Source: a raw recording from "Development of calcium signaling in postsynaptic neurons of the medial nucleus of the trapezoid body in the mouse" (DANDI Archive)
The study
The medial nucleus of the trapezoid body (MNTB) is an auditory brainstem relay of glycinergic neurons, each driven by a giant glutamatergic synapse, the calyx of Held. The authors imaged calcium in slices from mice aged one day to three weeks, spanning hearing onset (about day 12), during receptor agonists or trains of electrical stimuli.

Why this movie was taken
It is one of many recordings made to compare calcium signalling across ages and receptors. Here GABA and glycine were applied to a slice from a male mouse at postnatal day 2; application times and doses are not stored. Widefield GCaMP fluorescence (brighter when calcium rises; the raw file lists the indicator as unknown). Left: fluorescence, fixed contrast, not bleach-corrected. Right: smoothed dF/F against the first 40 s, with a rough bleaching correction; black -3%, dark grey no change, white +9%. 100 frames, about 6 s apart, 0 to 595.2 s; every second raw frame, pixels binned 4x4. Scale not recorded; orientation uncertain. Motion is uncorrected: paired light and dark edges suggest movement, slowly darkening cells may be bleaching, and bands or uniform shifts may be optical.

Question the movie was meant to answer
Does calcium in MNTB cells of this age change when GABA and glycine are applied, and if so, in which cells, when and how?

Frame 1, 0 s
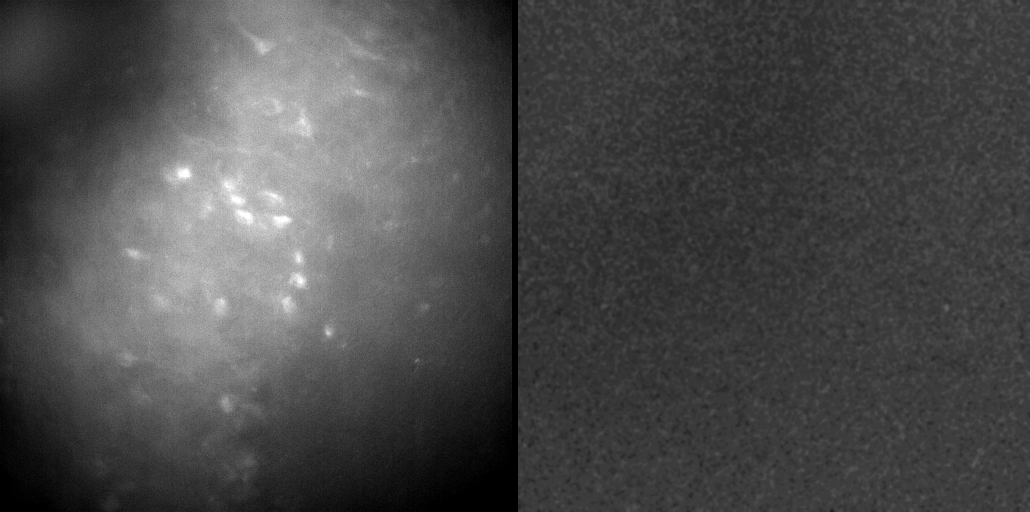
The system is a brainstem slice from a two-day-old mouse, in which MNTB principal neurons are just entering the period when calyces of Held form, as known from other work. In the mature circuit, a calyx drives each neuron with glutamate, and the neuron releases glycine onto its own targets while GABA and glycine inhibit it through chloride channels. Newborn auditory brainstem neurons generally hold more chloride, because KCC2 extrusion is still weak, so opening GABA-A or glycine receptors can let chloride leave and depolarise the cell. If that depolarisation is large enough, voltage-gated calcium channels open and GCaMP brightens; if it mostly shunts the membrane, calcium may stay flat or fall. The experiment tests which outcome prevails.

At present the cells appear to be at rest. A loose group of compact, bright somata stands out from diffuse neuropil and out-of-focus fluorescence, and a few cells at the tissue's upper part show tapering processes, so not every labelled cell is certainly a principal neuron. Brightness alone cannot separate strong indicator expression from high resting calcium or poor health. The dF/F map shows no cell-shaped signal, as expected within its own baseline period, so any later soma-shaped rise can be judged against this quiet start.

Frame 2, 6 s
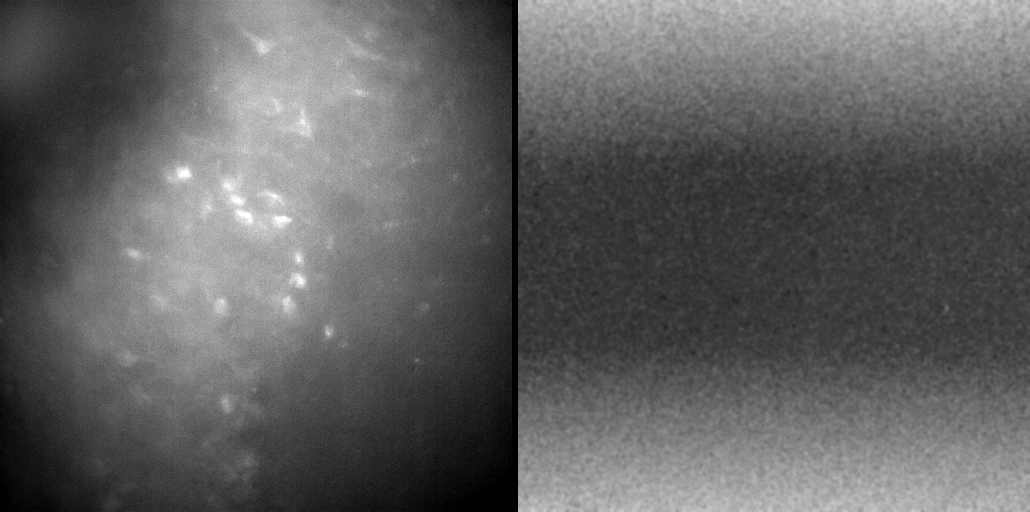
The MNTB cells remain at rest over these six seconds, with no sign that calcium has risen in any of them. The central group of bright somata keeps the same fluorescence, and the dF/F map shows no soma-shaped signal where these cells lie. This flat trace fits neurons whose voltage-gated calcium channels stay mostly closed, although activity briefer than the sampling interval could be missed.

The broad dF/F increase at the upper and lower edges is very probably not a calcium wave: it runs straight across the field, crosses the dim, cell-poor corner as readily as the labelled tissue, and ignores individual cells, so uneven illumination or camera exposure is the likelier cause. It could mask a small response in the tapering cells near the upper edge, but the central somata lie outside it and still provide a usable baseline. Nothing yet indicates that GABA or glycine has acted.

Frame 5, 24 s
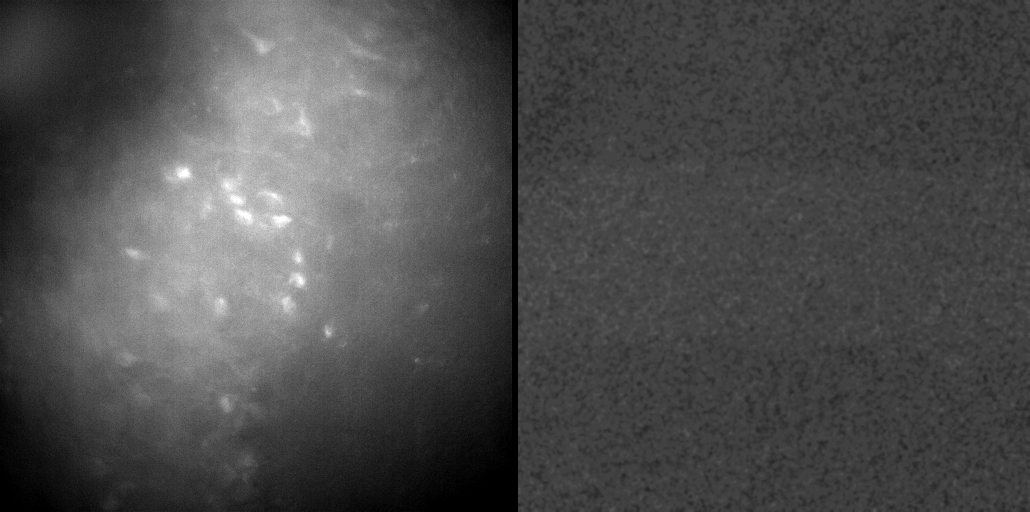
The MNTB cells stay at rest through 24 s: neither the central somata nor the tapering cells near the upper edge show a soma-shaped calcium rise in the dF/F map. The edge bands vanished between 12 and 18 s, all at once and without spreading, and left no decaying signal in any cell. This strengthens the earlier reading that they came from illumination or exposure, and the upper cells can now be judged as well.

The quiet makes sense for a slice. In intact newborn mice, as known from other work, the cochlea drives bursts through the auditory brainstem before hearing begins; slicing cuts off that input, so these neurons probably have little to push them to threshold. Sparse firing could still be missed at this sampling, and because these seconds belong to the dF/F baseline, steady resting calcium would not register. Nothing yet shows a response to GABA or glycine, or that either has reached the cells.

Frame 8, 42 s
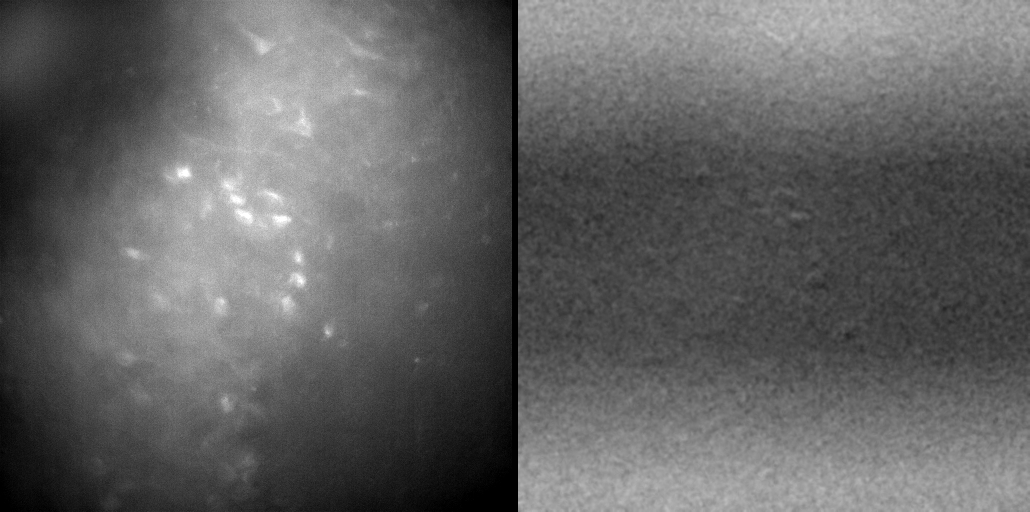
The MNTB somata still show no convincing calcium rise through 42 s, so their voltage-gated calcium channels probably remain mostly closed. The first change at the cells themselves is very small: at 42 s, faint, thin bright slivers line a few central somata and one tapering upper cell, while dark spots mark cells just below the central group. A neuron whose calcium rises should brighten across its whole soma, whereas edge-like light and dark marks fit the slice shifting or refocusing slightly. An early response in the central pair cannot be fully excluded, but it would need to grow and fill the somata to be believed.

The edge bands have returned abruptly in the same places, again crossing cell-poor tissue, which further supports an optical cause and once more obscures the upper cells. The baseline period has just ended, so a sustained response could now register, but none points to GABA or glycine acting yet.

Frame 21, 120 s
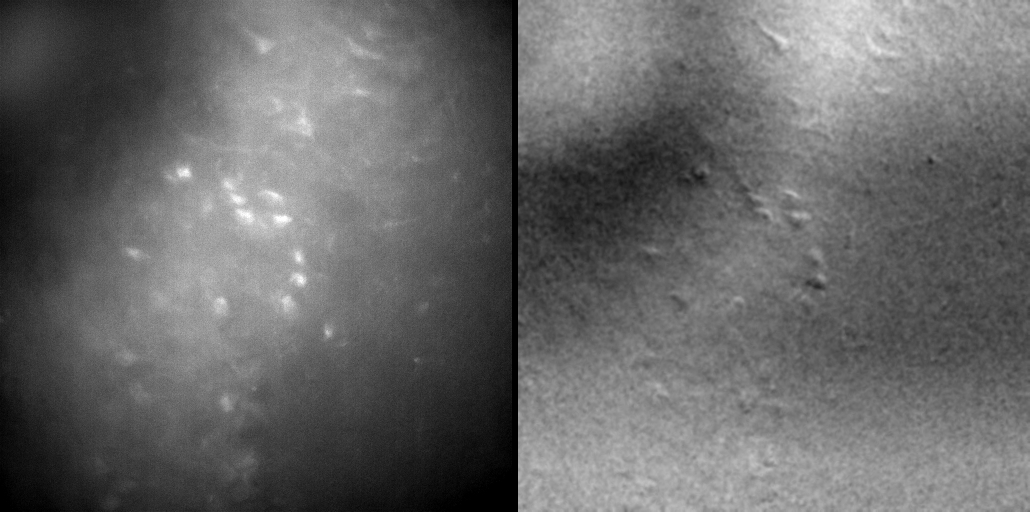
The MNTB neurons still give no convincing calcium response by 120 s, although the slice itself is changing position. From 48 s onward, the central somata, the cells just below them and the tapering upper cells gain paired light and dark edges, largely with the same orientation, as all parts of the slice shift together by a small fraction of a soma's width. Shared displacement explains this better than calcium entry, which should fill each soma. The upper central pair is the most ambiguous: its bright slivers strengthen at 66 s, weaken by 84 s and return at 120 s without filling the cells, coming and going with the shift itself. The return at 120 s comes with an abrupt lurch of the slice. Other recordings of this series also lurch near 120 s, so this may be a solution switch, although no drug time is stored.

The tissue margin darkens gradually while the adjoining labelled tissue lightens in the dF/F map, most clearly from 84 to 108 s. The tissue's own fluorescence is falling throughout, only more slowly in the pale strip than the correction assumes, so the strip gives no evidence of a neuropil calcium rise. Calcium channels therefore probably remain mostly closed; whether the GABA or glycine has arrived is still unknown.

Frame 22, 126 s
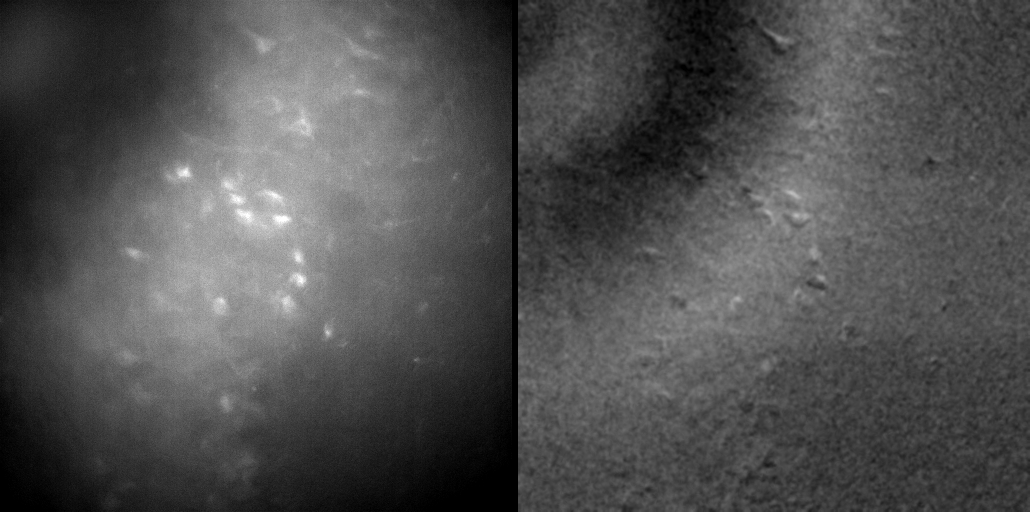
The MNTB neurons still show no convincing calcium response. The edge bands disappeared between 120 and 126 s, and the cells' own signals barely changed with them: the central pair keeps its bright slivers, the cells just below keep light and dark sides, and the tapering upper cell keeps a thin bright edge. No soma fills with signal, so these marks still fit slice displacement better than calcium entry, and voltage-gated calcium channels probably remain mostly closed.

With the bands gone, the darkened tissue margin and the paler strip of labelled tissue beside it stand out more clearly. The pairing follows the margin's contour, as expected if the tissue edge has drifted or tilted. A small neuropil calcium rise could add to the pale strip, but would not by itself explain the dark margin. The cells therefore give no sign of GABA or glycine acting, though a weak or purely shunting effect on the membrane could leave calcium unchanged.

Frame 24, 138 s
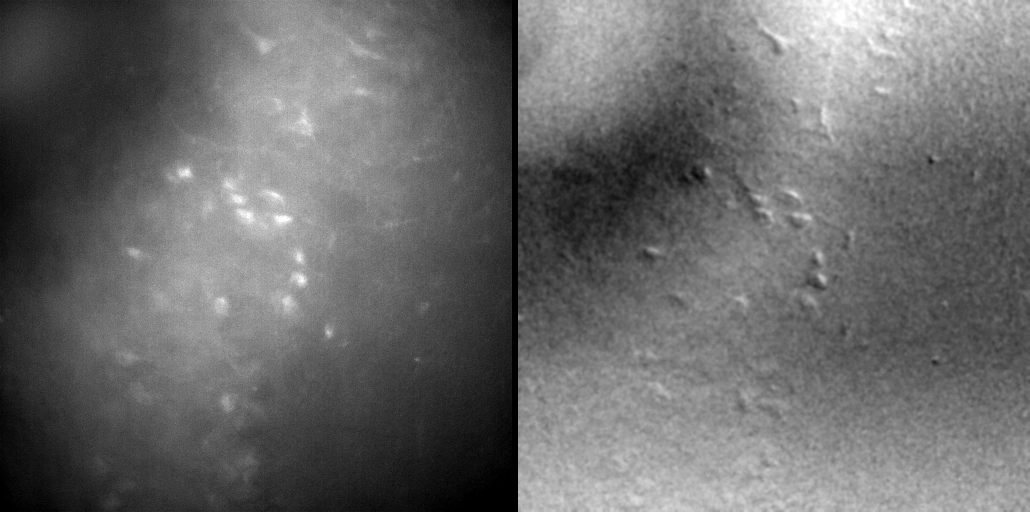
The MNTB neurons still show no calcium rise that fills a soma, but the slice seems to have moved further. By 138 s, the central somata and the two cells just below them have stronger bright edges paired with dark ones, and similar edges now outline a branched cell in the upper tissue and several faint cells lower down. Cells this far apart changing together, mostly along one side, fits displacement or refocusing better than calcium entry. The two cells below the centre brighten most, so a small rise there cannot be excluded.

The upper and lower bands return at 132 s and strengthen by 138 s, again crossing cell-poor tissue, so they are probably optical. The upper one is brightest over labelled tissue beside the margin, where fluorescence was already raised; drift probably adds to it, and a weak neuropil calcium rise could too. A change in bath flow during drug application could move the slice, but that is a guess.

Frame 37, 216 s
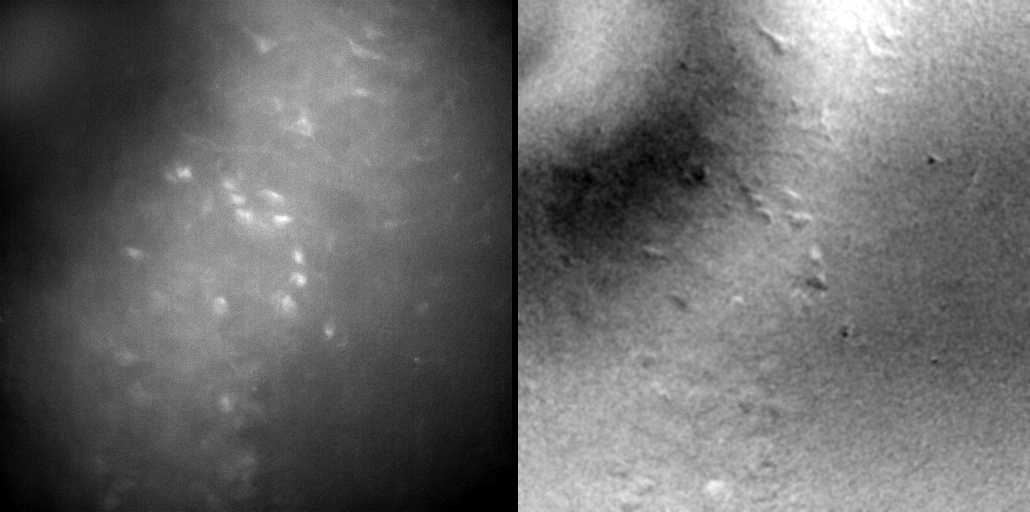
The MNTB cells now brighten together for the first time. From about 144 to 168 s, peaking at 156–162 s, one cell just below the central group fills with signal, and several central, margin and upper somata gain roughly 10–25% in contrast. The surrounding tissue pauses in its fading and brightens slightly. A shared calcium rise, as depolarising GABA or glycine would cause, could do this. However, the slice lurches back and forth over the same seconds, a few labelled cells dim instead, and the diffuse gain extends even to cell-poor tissue, so a brief shift in height or illumination explains it at least as well. By 174–180 s the somata are back near their earlier levels.

A different event follows in one place only. From 192 s, after a faint start at 186 s, a round, blurred, roughly soma-sized patch brightens near the lower end of the labelled tissue and stays bright through 216 s, with no dark partner, while the slice as a whole holds still. That fits calcium entry in a slightly out-of-focus cell better than slice movement. Drifting material could also produce it, because no cell is clearly distinguishable there in the fluorescence image. No neighbour joins, so spontaneous activity or calcium overload in one unhealthy cell is as plausible as a drug response.

The tissue margin lightens by 162 s and darkens again to 216 s.

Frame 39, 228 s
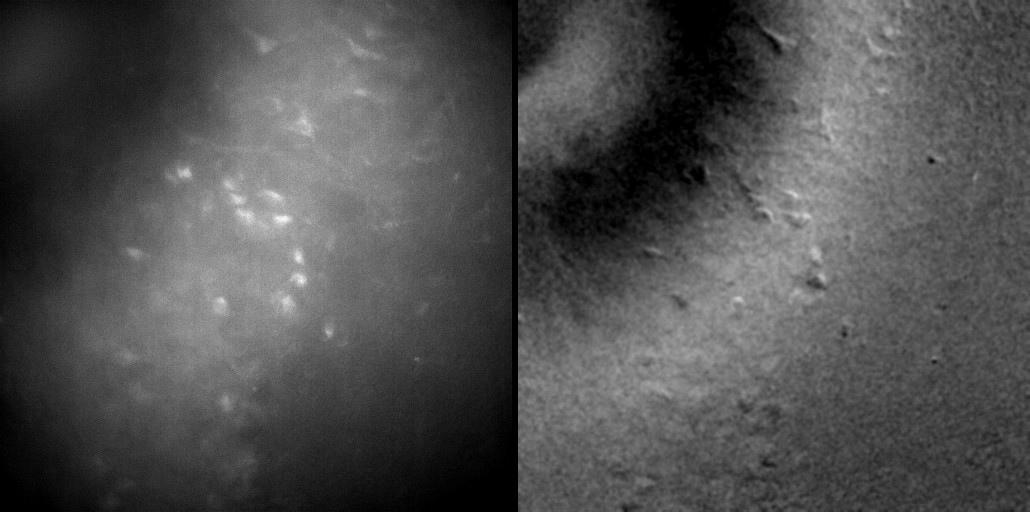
The one lower cell suspected of taking up calcium has lost its signal, while the rest of the MNTB population stays quiet. Its round patch is still nearly full strength at 222 s, mostly gone by 228 s and absent soon after, so if it was calcium entry, it was a rise lasting roughly half a minute rather than a lasting overload. A healthy cell could clear calcium through pumps and exchangers fast enough to explain that. The edge bands switched off at the same moment, but the patch had remained visible with the bands off at 198 s, so they did not make it. The slice did not jump as it vanished, either, which leaves a transient in one out-of-focus cell or a piece of material drifting through as the main explanations.

The central somata and the cells below them keep their paired edges almost unchanged, so loss of the bands uncovers no hidden response there or in the upper cells. The tissue margin remains dark beside a paler strip. No coordinated response to GABA or glycine is visible in these seconds.

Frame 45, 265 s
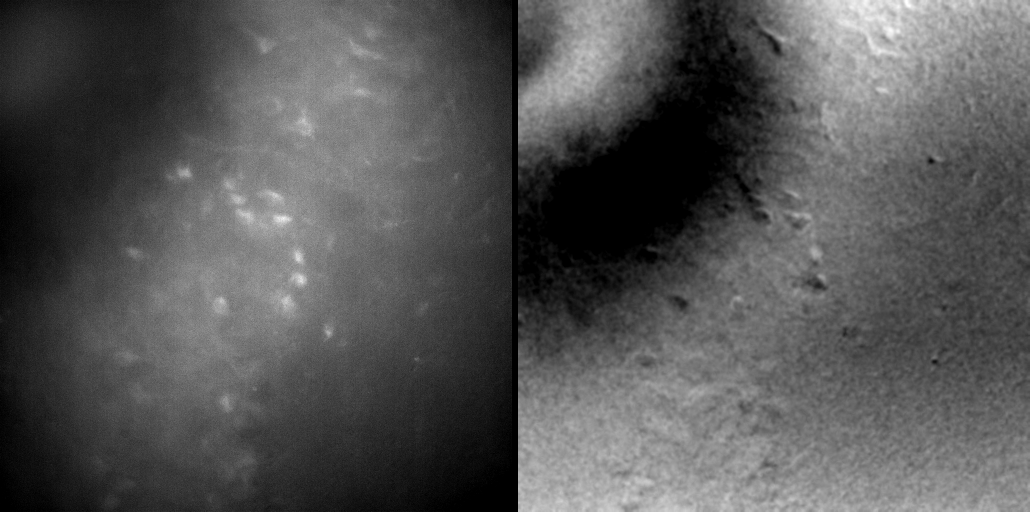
The MNTB neurons show no calcium rise, while the labelled cells along the tissue margin are now fading faster than the rest. The dark zone along the margin deepens steadily from 228 to 265 s and spreads into the neighbouring labelled tissue, as the cell-poor corner beyond it brightens in an arc. Several somata caught in the zone have lost about a third of their contrast, against 5–15% for many cells farther in, yet their outlines stay as sharp as before, so they have not simply slipped out of focus. In the corner, a large blurred object, well out of focus, is drifting toward the tissue. That drift accounts for the arc, and the object could also shade the margin. Stronger local bleaching is possible too. Inhibition lowering calcium should follow cell types rather than a smooth front, but cannot be excluded.

The central somata and the cells below them keep their paired edges, some slightly softer, and none fills, so any GABA or glycine that has arrived has not produced lasting calcium entry. Shunting without calcium entry remains possible.

The edge bands flicker on and off between samples, too abruptly for tissue calcium, and the lower cell's round patch does not return with them.

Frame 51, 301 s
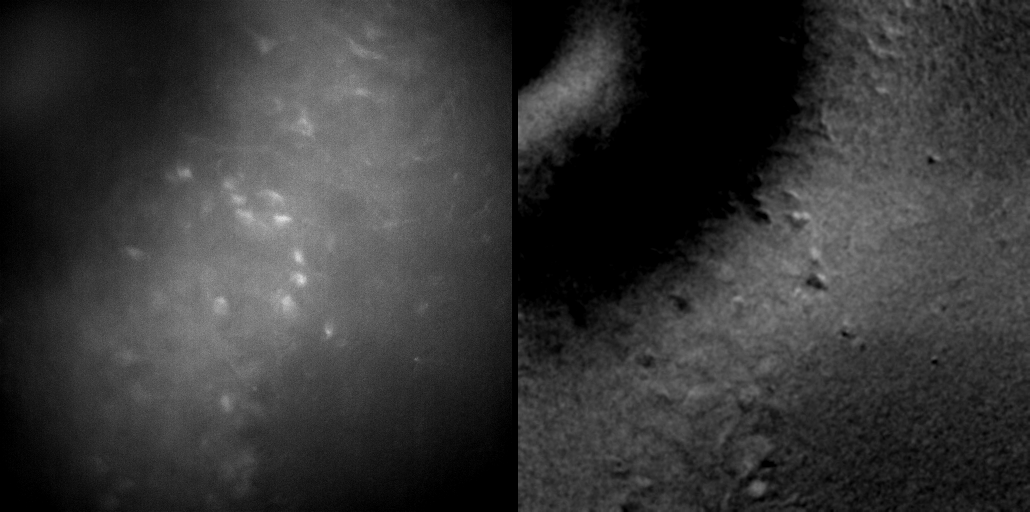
A second cell near the lower end of the labelled tissue may now be taking up calcium, while the central MNTB neurons remain quiet. A round, filled, soma-sized patch appears faintly at 295 s and is bright by 301 s, at a different spot from the patch seen at 192–222 s. Its abrupt start and filled shape fit calcium entry better than the edge marks elsewhere, and it stands out with the edge bands off. The slice lurches slightly at 294–300 s, however, and several other recordings of this series lurch near this time. A solution switch could therefore have depolarised the cell, or merely moved material into view. Just above it, a weaker patch has been growing gradually beside a dark spot on a cluster of labelled cells; that pairing fits slow displacement of the cluster.

The central somata keep nearly unchanged paired edges without filling, arguing against a population-wide response. The dark margin spreads further into labelled tissue, most strongly by 301 s, and its smooth front still argues against inhibition of particular cells, although the final general darkening is partly the bands switching off.

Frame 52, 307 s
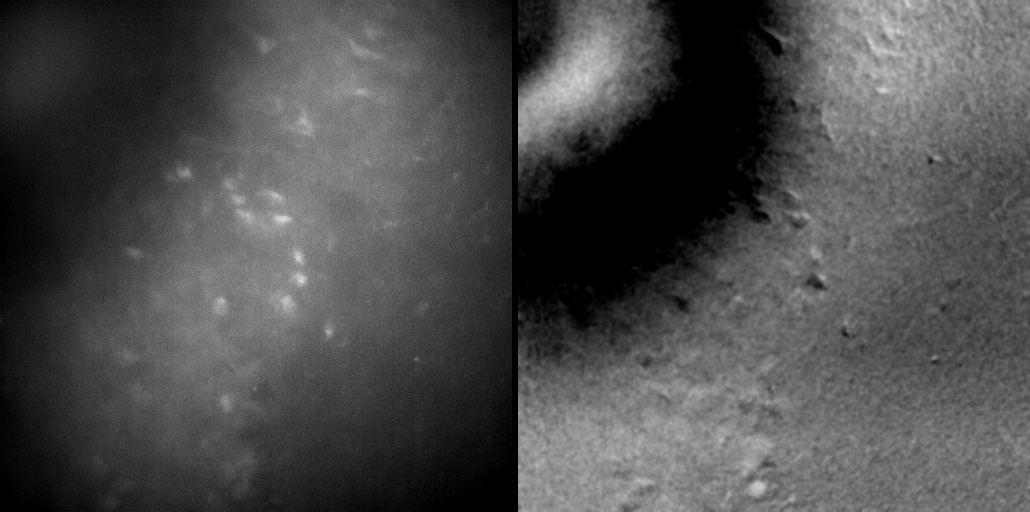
The MNTB neurons show no new calcium response over these six seconds. The central somata and the cells below them keep their paired edges, slightly softer in the upper pair, and none fills, so sustained calcium entry through voltage-gated channels remains unlikely there.

The lower of the two candidate cells near the end of the labelled tissue keeps its compact, filled patch, while its neighbour blends more into a brighter surround. Persistence across the return of the edge bands argues against a purely optical flash, but does not separate a sustained calcium rise from material that has shifted into focus. No further cells join them, as a population depolarised by GABA or glycine probably would.

The lightening of the upper and lower tissue is abrupt and extends into cell-poor areas, so it probably reflects the bands rather than neuropil calcium. The dark margin persists beneath it, and a tiny isolated spot far from the central group changes from dark to mostly bright, consistent with continuing small slice movements.

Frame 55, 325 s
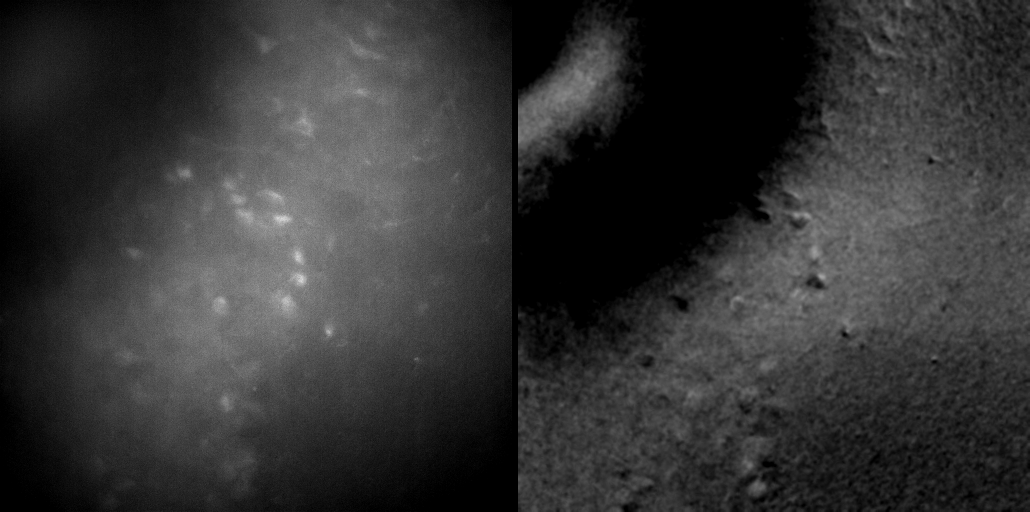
The central MNTB neurons remain without a sustained calcium rise through 325 s. Their somata, and the cells just below, keep nearly the same light and dark edges and none fills, so any GABA or glycine present is not driving lasting calcium entry there.

The lower of the two candidate cells keeps its signal as the optical bands switch off, on and off again, so the bands do not create it. It stays round and filled through 325 s, only slightly weaker at the end, and the dark streak above it was already there at 301 s. A plateau of this kind fits a calcium elevation lasting tens of seconds in one out-of-focus cell; settled material remains the alternative. A faint patch farther up the tissue emerges at 319 s and persists at 325 s, but it is too weak to count as a recruited neuron.

Comparing moments with the bands in the same state, the dark margin spreads only slightly. This slow, smooth advance still does not look like synaptic inhibition of individual cells, and the larger swings in tissue brightness follow the bands.

